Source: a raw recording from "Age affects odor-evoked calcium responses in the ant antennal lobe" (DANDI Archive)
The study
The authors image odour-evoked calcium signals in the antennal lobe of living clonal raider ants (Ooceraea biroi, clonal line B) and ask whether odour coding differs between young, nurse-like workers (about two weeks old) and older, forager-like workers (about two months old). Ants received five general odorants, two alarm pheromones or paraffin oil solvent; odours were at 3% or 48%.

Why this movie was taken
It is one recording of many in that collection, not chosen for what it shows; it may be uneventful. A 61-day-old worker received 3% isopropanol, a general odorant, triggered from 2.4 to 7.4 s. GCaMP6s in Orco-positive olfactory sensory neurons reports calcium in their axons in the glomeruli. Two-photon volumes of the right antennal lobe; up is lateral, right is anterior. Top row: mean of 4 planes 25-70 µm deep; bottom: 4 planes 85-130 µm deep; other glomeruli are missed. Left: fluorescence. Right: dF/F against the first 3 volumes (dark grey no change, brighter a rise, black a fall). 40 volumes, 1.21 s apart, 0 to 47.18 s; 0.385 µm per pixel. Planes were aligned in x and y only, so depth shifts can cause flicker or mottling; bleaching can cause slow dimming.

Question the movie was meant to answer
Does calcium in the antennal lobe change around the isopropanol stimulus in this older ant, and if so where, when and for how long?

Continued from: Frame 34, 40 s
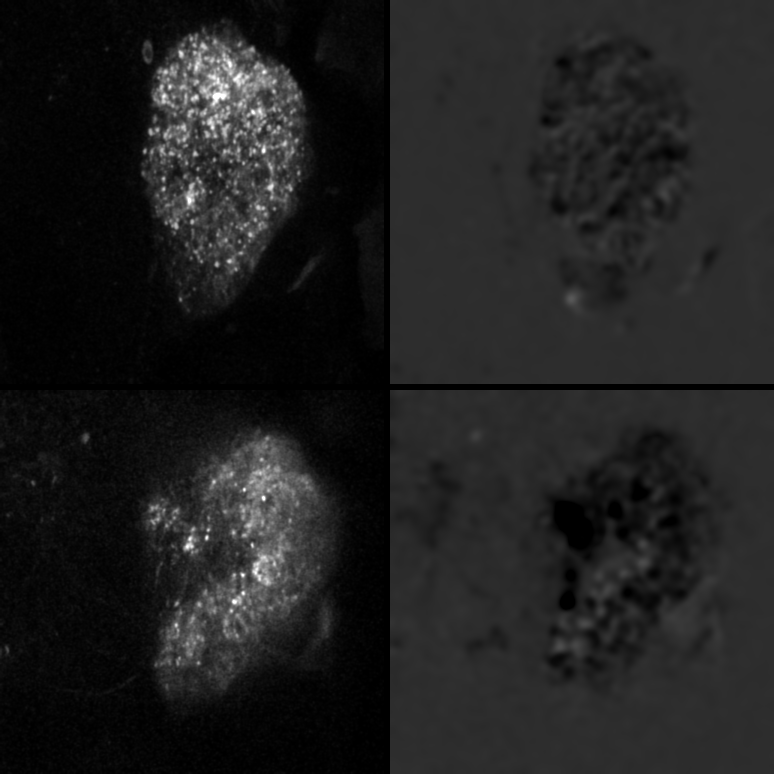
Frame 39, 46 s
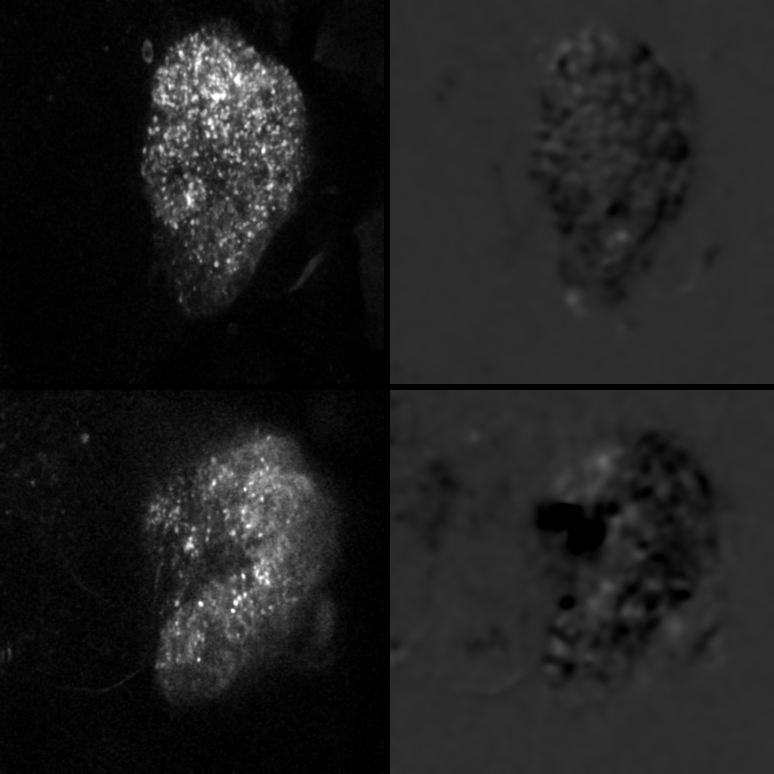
The shallow axons go through one more displacement, nearly 39 s after isopropanol was triggered off. From 42 s, rises gather in the lobe's posterior and central part while punctum-sized falls line its margins. Both peak at 44-45 s, then collapse to mild mottling by 46 s. A centre that brightens as the rim darkens fits a rounded neuropil cut at a different depth. The sliver anterior to the lobe also flips from rise to fall between 42 and 44 s, and the loss within one volume is abrupt for GCaMP6s.

In the deeper lobe, the ring of puncta and the core rises fade after 40 s. The posterior-lateral rise returns at 46 s as the fibre posterior to the medial lobe brightens, again pointing to movement. The clump's fall and the shallow medial-tip rise persist, probably from lasting displacement.

So far, no glomerulus shows a convincing isopropanol response, though movement could hide a weak one.

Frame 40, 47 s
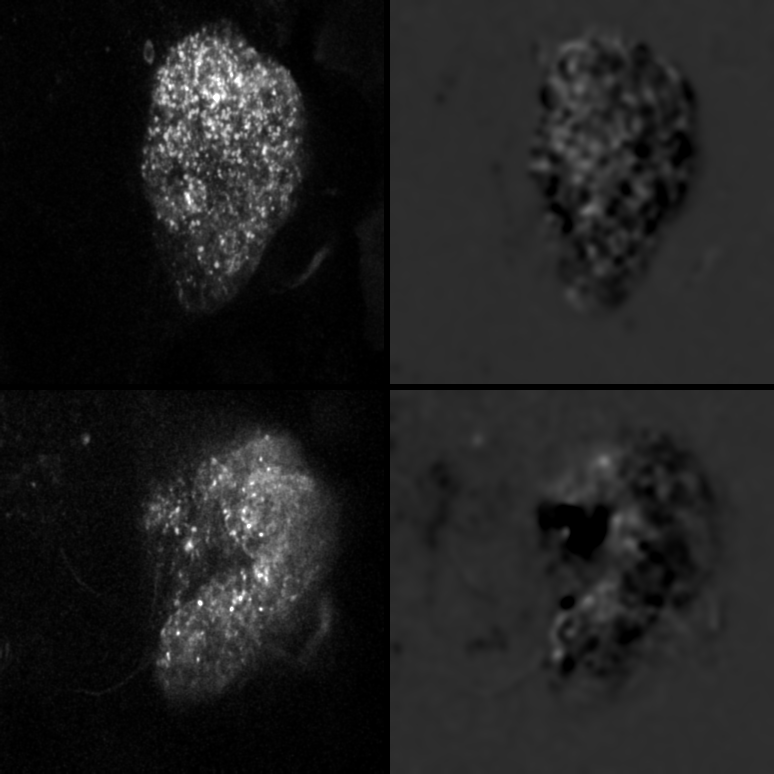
The antennal lobe ends the recording still being displaced, almost 40 s after isopropanol was triggered off. Within one volume, the shallow axons return from mild mottling to rises in the posterior and central lobe with punctum-sized falls along the margins, much like the patterns at 4, 24 and 44-45 s, so one stereotyped movement probably recurs with or without odour. The sliver anterior to the lobe loses its fall in the same step, and the medial-tip rise fades, so that punctum is probably slipping out of focus.

In the deeper lobe, the posterior-lateral and core rises are present as in earlier returns of this arrangement, and the fibre posterior to the medial lobe fades. The clump's fall persists although its puncta still glow, fitting lasting displacement better than prolonged inhibition.

Across the movie, no glomerulus shows a convincing rise tied to the odour; the one stimulus-timed calcium signal is in the beaded fibres posterior to the lobe, at 5-12 s, and no later jolt revived it. This does not show that the old ant's lobe fails to respond to 3% isopropanol: movement began during the stimulus and could hide a weak response, and some glomeruli lay outside these planes.

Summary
In this ant's antennal lobe, odorant receptors with Orco drive sensory neurons whose axons bring odour signals into glomeruli. Calcium entering active terminals triggers transmitter release and brightens GCaMP6s. At rest (0 s), the axons form a dense, punctate arbor around a dimmer deep core, and faint beaded fibres lie posterior to the lobe.

Those fibres give the clearest calcium signal. At 5 s, about 2.4 s after isopropanol was triggered, they brighten in place by about 85% in the deeper planes, decline during and after the odour, and are back at rest by 12-13 s. Strands beside the shallow lobe follow, peaking near 50% at 6 s.

The lobe itself mainly moves. It jolts at 4 s, with rises and falls the size of single puncta; nearly the same shallow pattern recurs at 24 and 47 s, so displacement explains it. From about 24 s the deeper lobe switches between two arrangements while drifting slowly. Falls around a posterior clump began during the odour and were largest late on, probably because bright axon structures left the planes. One compact spot beside the clump rose about 20% during the odour and nearly 40% at 12-15 s, then faded. The deeper lobe ended about 11% dimmer; bleaching and displacement cannot be separated here.

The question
Yes in part. Calcium very probably rises in fibres just posterior to the lobe, from 5 s to about 12 s, starting during the stimulus. The same fibres brightened at 4-5 s in another isopropanol and an ethanol recording from this ant, and they stayed dim when the lobe returned to its 10-16 s arrangement at 19 s and through the later jolts. Depth shift alone therefore does not explain them. Without a solvent trial, the signal cannot be assigned to odour rather than air or the ant's own movement.

Within the lobe, I see no glomerulus with a convincing rise that starts with isopropanol, holds and then decays. A rise of about 30% across a 12 µm glomerulus would probably have stood out from the movement; one of 10% could well be hidden, as could glomeruli outside these planes. One ant says nothing about age.

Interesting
1. The beaded fibres posterior to the lobe (5-12 s) could be Orco-positive axons that end outside the lobe, as reported for mosquito proboscis neurons (PMC5063964), or other neurons expressing the sensor, perhaps modulatory or linked to movement. I am fairly confident of the calcium signal, not of the cell type. Solvent and no-air trials, with anti-GFP and Orco staining, would separate these.

2. The lobe shifted at 4 s in all three recordings I compared from this ant, so the stimulus may make this ant move. I am fairly confident of tissue movement and moderately of the link, since similar jolts occur long after the odour. Filming the antennae and mouthparts during odour, solvent and no-air trials would test it.

3. The compact deep spot could be a calcium rise in one glomerulus, because its puncta keep their layout as they brighten. My confidence is low: its main step came about 5 s after the odour, a dark clump adjoins it, and the same site did not brighten around the odour in the other isopropanol recording. Three-dimensional registration and a calcium-independent marker would decide.

